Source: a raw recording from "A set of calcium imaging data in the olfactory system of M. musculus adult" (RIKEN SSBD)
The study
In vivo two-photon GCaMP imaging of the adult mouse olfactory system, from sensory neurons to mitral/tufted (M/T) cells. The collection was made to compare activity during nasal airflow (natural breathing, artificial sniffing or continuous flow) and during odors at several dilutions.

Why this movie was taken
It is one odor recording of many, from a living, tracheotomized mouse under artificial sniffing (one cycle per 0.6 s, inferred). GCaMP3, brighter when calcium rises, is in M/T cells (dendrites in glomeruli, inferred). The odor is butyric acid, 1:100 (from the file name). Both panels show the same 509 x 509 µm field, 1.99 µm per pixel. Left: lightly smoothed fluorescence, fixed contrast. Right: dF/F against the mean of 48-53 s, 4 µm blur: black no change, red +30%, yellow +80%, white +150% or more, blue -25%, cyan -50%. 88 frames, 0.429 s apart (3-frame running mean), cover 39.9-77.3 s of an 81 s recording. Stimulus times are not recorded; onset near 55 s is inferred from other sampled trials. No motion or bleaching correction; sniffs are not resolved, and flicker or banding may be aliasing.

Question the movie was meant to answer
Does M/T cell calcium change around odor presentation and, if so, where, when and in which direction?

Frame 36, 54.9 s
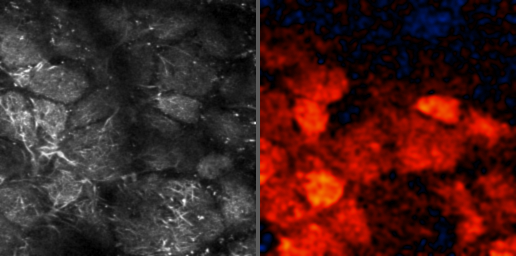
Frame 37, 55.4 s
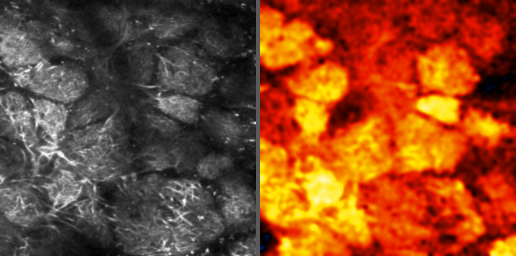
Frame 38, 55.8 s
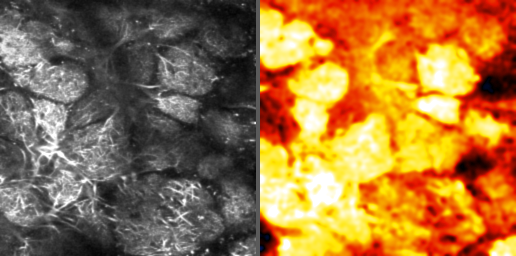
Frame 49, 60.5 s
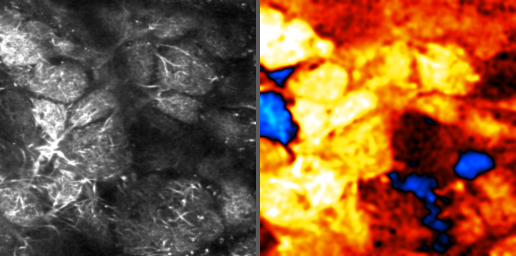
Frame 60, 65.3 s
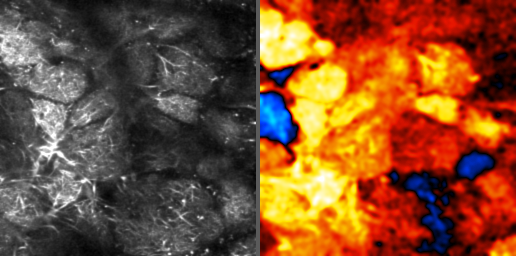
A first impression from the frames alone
Late ramp at odor onset and a surge at offset in the same glomerulus. Seen: this glomerulus is at or just below reference at 54.9 s while its neighbours rise, is still weak at 55.8 s, and becomes very bright only by about 58 s. It declines, then surges at 67.4-68.7 s with its dendrite, to about +140% (value from the notes), as most neighbours collapse. Inference: one mechanism could explain both events: strong early inhibition delays the first response as it adapts, and its removal at offset releases firing. Two populations of sensory input, or mechanical/airflow input changing at the valve switch, are alternatives.

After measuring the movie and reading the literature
One glomerulus starts late, then surges at offset
In three of three recordings of one field in a mouse's smell center, one cluster of nerve-cell branches brightened about a second after its neighbors when butyric acid apparently began and surged as they dimmed when it apparently ended; why it does so was not tested.

Untested first: the mechanism. Blank, odor-duration, dilution, sensory-terminal and drug recordings are needed, and none could be opened.

Mitral and tufted (M/T) cells send dendrites into glomeruli, each fed by one receptor type. In this movie most glomeruli brighten near 55 s and many fade near 67 s, presumably odor on and off. The elongated glomerulus does otherwise, and the first reader saw it correctly. It is flat when its neighbors are at +31%, reaches half its peak 0.86 s after them, and peaks at +236%. It sags to +113%, then rises to +217% within about a second while they fall from +104 to +43%. Its dendrite follows. The sequence occurs in 3 of 3 recordings of the field, with lags of 0.86, 1.10 and 1.08 s. That is one glomerulus in, apparently, one mouse.

The image does not move. Running averaging affects neighbors equally and cannot create the lag or surge. Mixed light from one focal plane can hide or mimic a dip. A plain dip below reference is seen in 1 of 3 trials, and modestly (-9%, about 2 SD). Subtracting the surrounding ring gives a dip in 3 of 3, weak in the main movie, but the ring contains active tissue.

Is one mechanism behind both events? Several measurements go against the simple version. The onset peak fell from 114 to 38 to 22 units while the offset rise stayed near 50. That constancy is softer than it looks: as percent of baseline the rise is 103, 72, 75%, and main-movie peaks are slightly clipped. Still, onset changed far more than offset. An inhibition that had adapted within three seconds would leave little to release nine seconds later. Only 3 of 6 offset-surging regions start late; others start early. Nor do three drawn neighbors look like the source, since they weakened when the target was most held back, though one other cluster did not. In favor, the very slowest patches do surge at offset.

Sustained suppression under variable excitation fits best, at about even odds. Whether it arises in the bulb or is already in the sensory input is open; one study found M/T suppression nearly always mirrored in glutamate input. A dark square neighbor, which peaks early, collapses and recovers after offset, may have a different cause.

The nearest opened paper, PMC4219419, already reports late and occasional OFF responses in mitral cells. What remains is their pairing in one glomerulus, repeated three times, with onset more variable than offset. The source paper was unreadable and may plot these trials.

Verdict: a repeatable observation of a known kind; the explanation is undecided.

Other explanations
1. Sensory input itself is late or suppressed and has an offset component, passed to M/T cells: about 40%; untested. PMC8059884 found M/T suppression nearly always mirrored in glutamate input. It overlaps with the best explanation except for where suppression arises.
2. Depolarization block of sensory neurons at high concentration: about 5% for this glomerulus. It predicts an early peak then collapse. The dark square neighbor does that (+179% at 55.8 s, +17-18% at 57.9-59.2 s, second rise about 69 s); the target does the opposite in 3 of 3.
3. Inhibition scaled by the drawn neighbors: weakened. The left, below and upper-left neighbors respond less in trials 8-9, yet the target is held back more. A lower-left cluster does not weaken (+230, +259, +246%), so one specific source is possible.
4. Valve or airflow change: about 10%; needs a blank; selectivity for a few glomeruli does not exclude it.
5. Processing or optics: under 3% for the sequence. The 3-frame mean and one focal plane blur time and mix haze, but equally for neighbors; they cannot give a 0.9-1.1 s relative lag or an offset rise. They can shift lag by part of a frame, hide or mimic a dip, and clipping affects amplitudes.
6. Spontaneous bursting: under 2%, given 3 of 3; trial 9 does show a +13% bump before onset.
Percentages for 1 and the best explanation are for the leading account; the remainder is shared.

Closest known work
NEAREST, opened: PMC4219419, two-photon GCaMP of anesthetized mouse bulb. Same: mitral responses to 15 s odors are heterogeneous, most peak late, and some are OFF responses. Differs: single cells; no OFF responses in almost 1000 tufted cell-odor pairs; in the passages read, no glomerulus with late onset plus offset surge across repeats. Left as new: only that pairing in 1 glomerulus in 3 of 3 trials, with onset size varying far more than offset size.
PMC3578271 (opened): OFF responses of juxtaglomerular neurons that track odor duration. Other cell type.
PMC8059884 (opened): facilitating and suppressive glomerular responses; M/T suppression mirrored in input.
PMC8127944 (opened): M/T glomeruli in plumes; cites excitatory rebound after inhibition in tufted cells.
PMC12236928 preprint (opened): later-activated glomeruli's M/T cells suppressed by earlier ones, within a sniff.
PMC11908152 preprint (opened, no match for offset, rebound or delayed). PMC7073388 (opened): no OFF finding in passages read.
PMC3761593 (from memory) not in the collection.

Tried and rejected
Drift, shift and clipping as the cause of the sequence; ROI size, glomerulus half, gamma and ring subtraction do not remove the offset rise in any of 3 trials. 'Late glomeruli are the ones that surge': not a rule, 3 of 6 regions; patch rho -0.16 to -0.30, patches not independent. Plain drop below baseline: 1 of 3 trials. Offset rise constant within 2%: dropped, holds only for the whole core in display units. Depolarization block for the target: wrong order. Inhibition proportional to drawn neighbors: wrong direction. Movie _6: not available.

